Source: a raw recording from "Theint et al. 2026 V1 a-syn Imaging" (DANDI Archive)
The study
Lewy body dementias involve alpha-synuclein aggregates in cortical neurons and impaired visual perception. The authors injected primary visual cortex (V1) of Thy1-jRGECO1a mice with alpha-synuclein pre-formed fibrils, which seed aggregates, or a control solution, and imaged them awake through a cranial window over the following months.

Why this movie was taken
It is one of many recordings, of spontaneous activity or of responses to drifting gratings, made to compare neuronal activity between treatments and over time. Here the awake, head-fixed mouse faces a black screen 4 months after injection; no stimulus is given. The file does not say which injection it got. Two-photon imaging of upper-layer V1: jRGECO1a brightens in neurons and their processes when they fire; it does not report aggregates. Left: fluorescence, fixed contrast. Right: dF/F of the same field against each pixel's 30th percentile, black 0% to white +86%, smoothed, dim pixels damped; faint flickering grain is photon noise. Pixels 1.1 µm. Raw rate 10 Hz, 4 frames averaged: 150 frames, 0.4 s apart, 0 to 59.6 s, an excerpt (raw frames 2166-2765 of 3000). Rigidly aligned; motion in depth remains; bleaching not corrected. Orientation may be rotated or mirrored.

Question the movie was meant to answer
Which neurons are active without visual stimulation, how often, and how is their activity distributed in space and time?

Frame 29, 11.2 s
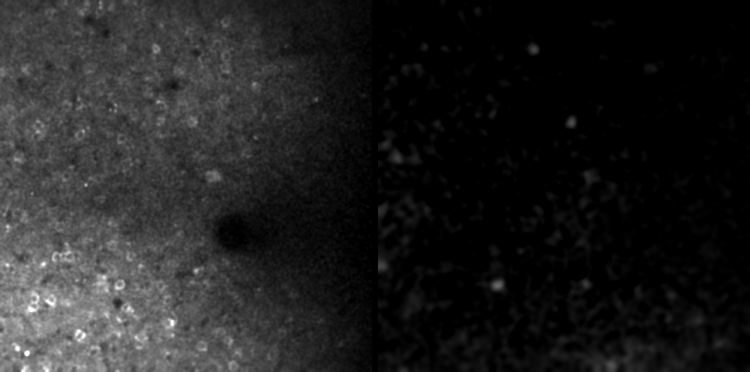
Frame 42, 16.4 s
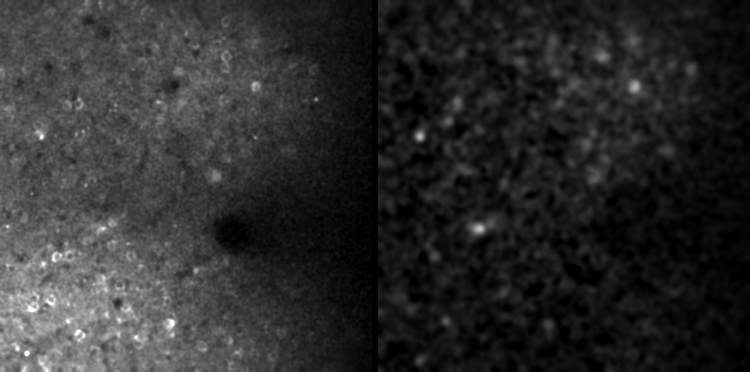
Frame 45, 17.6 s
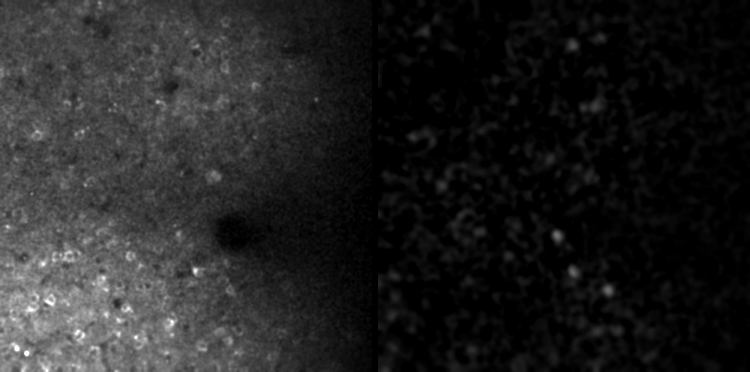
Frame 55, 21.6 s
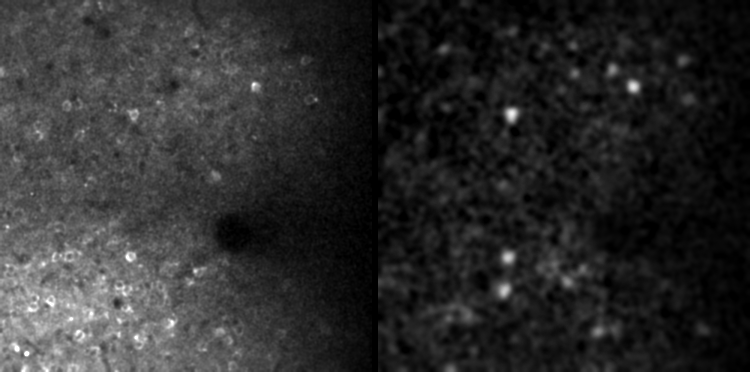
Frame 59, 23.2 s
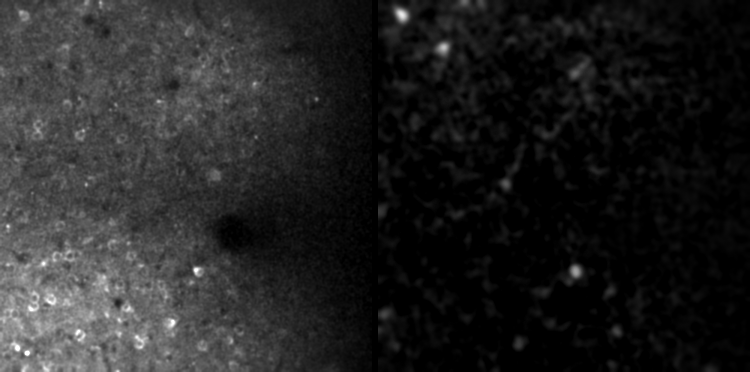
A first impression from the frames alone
Touching neurons hand a period of strong firing from one to the other over tens of seconds. Frames: the first cell fires at 8.0 and 10.0 s and is then little seen until about 39 s. It goes from weak (38.8-40.0 s) to intense (42.8-46.0 s), fires again at 48.8-49.2 and 53.2 s, and drops out. Its neighbour then carries the strong signal at 54.4 and 57.6-59.6 s. The notes describe turn-taking; the slower pattern adds an escalating epoch in one cell followed by an epoch in the other. Inference: slow excitability changes or separate presynaptic groups, and possibly local inhibition. The summary found their overlap no lower than chance, so mutual suppression is not shown. One minute gives only one late handover.

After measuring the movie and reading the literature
Two nearby neurons burst in turn, once
In one minute of recording, one of two neighbouring brain cells had a busy spell late on and the other followed it, but over the whole minute their timing is no more separate than chance, so there is no evidence that one handed activity to the other.

Tests that came out against my reading or could not be run come first. In the last 24 s alone, the order of the two cells' spells is unusual (p=0.009; 0.008-0.0135 across neuropil corrections), and only 2 of 243 to 11 of 843 distant pairs do as well in that window. The full five-minute record, arousal measures, stimulation and a true depth calibration were not available.

The movie shows upper-layer V1 of an awake mouse at a black screen. In one pair of cells about 13 µm apart, cell A fires moderately at 5-10 s, is mostly quiet until 36 s, has strong transients at 43, 46, 49 and 53 s, and is silent from 54 s. Cell B is active at 54.4 s and 57.6-59.6 s. That much is seen. The first account leaves out that B's largest event is at 8.8 s, with others near 14, 16 and 22 s, and that B rises at 53 s while A still fires, perhaps partly through bleed. Whether the cells touch is unsettled: the mean image has a gap that brightens when they are active.

The unusual late order was noticed first and tested in the window where it was noticed. Over the whole minute it is ordinary: p=0.28-0.39 across neuropil corrections. 6,610 of 10,366 distant pairs and 43 of 63 near pairs are at least as separated. When distant pairs may also choose among four windows, 56 of 1,321 reach p<=0.01. The two cells are not anticorrelated and coincide as often as expected. The first 24 s show no separation (p=0.26). The test finds a complete early/late segregation every time but a half-strength one only 30% of the time, so a weak tendency is not excluded.

Processing is an unlikely source. Focus is stable to within roughly a 1-2 px blur, alignment to 0.4 px, and B fires while A is silent. Averaging to 0.4 s hides faster order. Excerpting 60 of 300 s can make random spells look like epochs and leaves only one changeover.

I read this as two independently bursting cells (about 78%), or slow state changes acting differently on each (about 16%); mechanism is untested. This speaks for this one pair only. Slow rate changes in single cortical neurons are documented (PMC6458908), and nothing new remains. The source preprint could not be opened.

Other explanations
1. Slow excitability or arousal changes that act differently on each cell, without coupling (about 16%). For: late-window p=0.009, clustering of each cell, slow rate changes established in cortex (PMC6458908). Against: one spell per cell, no pupil or running data; cells clustered at p<0.05 are 10 of 118 in the field, little above chance (binomial p=0.07).

2. Local inhibition or causal handover (about 3%). For: order and spacing. Against: no negative correlation, coincidence at chance, A silent and B active early without a sequence. Not tested: stimulation or paired recording.

3. Depth or tilt change (about 2%). Against: stable local structure and A's resting level, early B events with the same ring. A small depth change would pass the check, as 1 px blur does.

4. Bleed between cells (about 1% for B's late spell). B's outer edge is between -0.02 and 0.27 at A's peaks, so the B rises at 48.8 and 53.2 s may be partly bleed; B's late events occur with A silent.

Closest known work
Nearest: PMC6458908 (passages opened). Single cortical neurons in head-fixed mice change rate over tens of seconds to minutes; spike-count variance in minute bins about 10-fold above that expected from fast dynamics; many are anticorrelated with the population on slow timescales. Same: slow epochs in single cells. Differs: electrophysiology, frontal cortex, hours of data, no neighbour handover. Nothing is left as new: the only remainder is one ordered pair of spells in two close cells.

PMC5766587 (passages opened): anticorrelated groups over seconds in isolated S1 in vitro, split by layer. This pair is not anticorrelated.

PMC8643497 (passages opened): fibril-seeded mice, S1 two-photon imaging; stationary pairwise correlations did not differ from control. No sequence analysis.

Abstracts only: PMC8376248 (V1 ensembles over weeks); PMC5911487 (single-cell stimulation and neighbours in V1).

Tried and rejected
- Separation tests on whole minute and late window, against distant and near pairs, circular shifts and event repositioning. Late window came out against my reading.
- Thresholds 0.15-0.4 and neuropil coefficients 0-1.
- Positive controls: planted handover found by repositioning but not by circular shift of the handover index (p=0.31); power.
- A check, with 400 draws, did not list this pair among near pairs with best-of-four p<=0.02, although a check gives 0.009 in the late window; the difference was not resolved and the value least favourable to me is reported.
- Outer-edge masks, focus with synthetic blur and shift, resting level.
- Same pair at 3 months: not found. rec_16236300 and rec_16236008 have 28 and 7 usable cells.
- Not possible here: full 3,000-frame record, pupil or running, stimulation, true depth calibration.

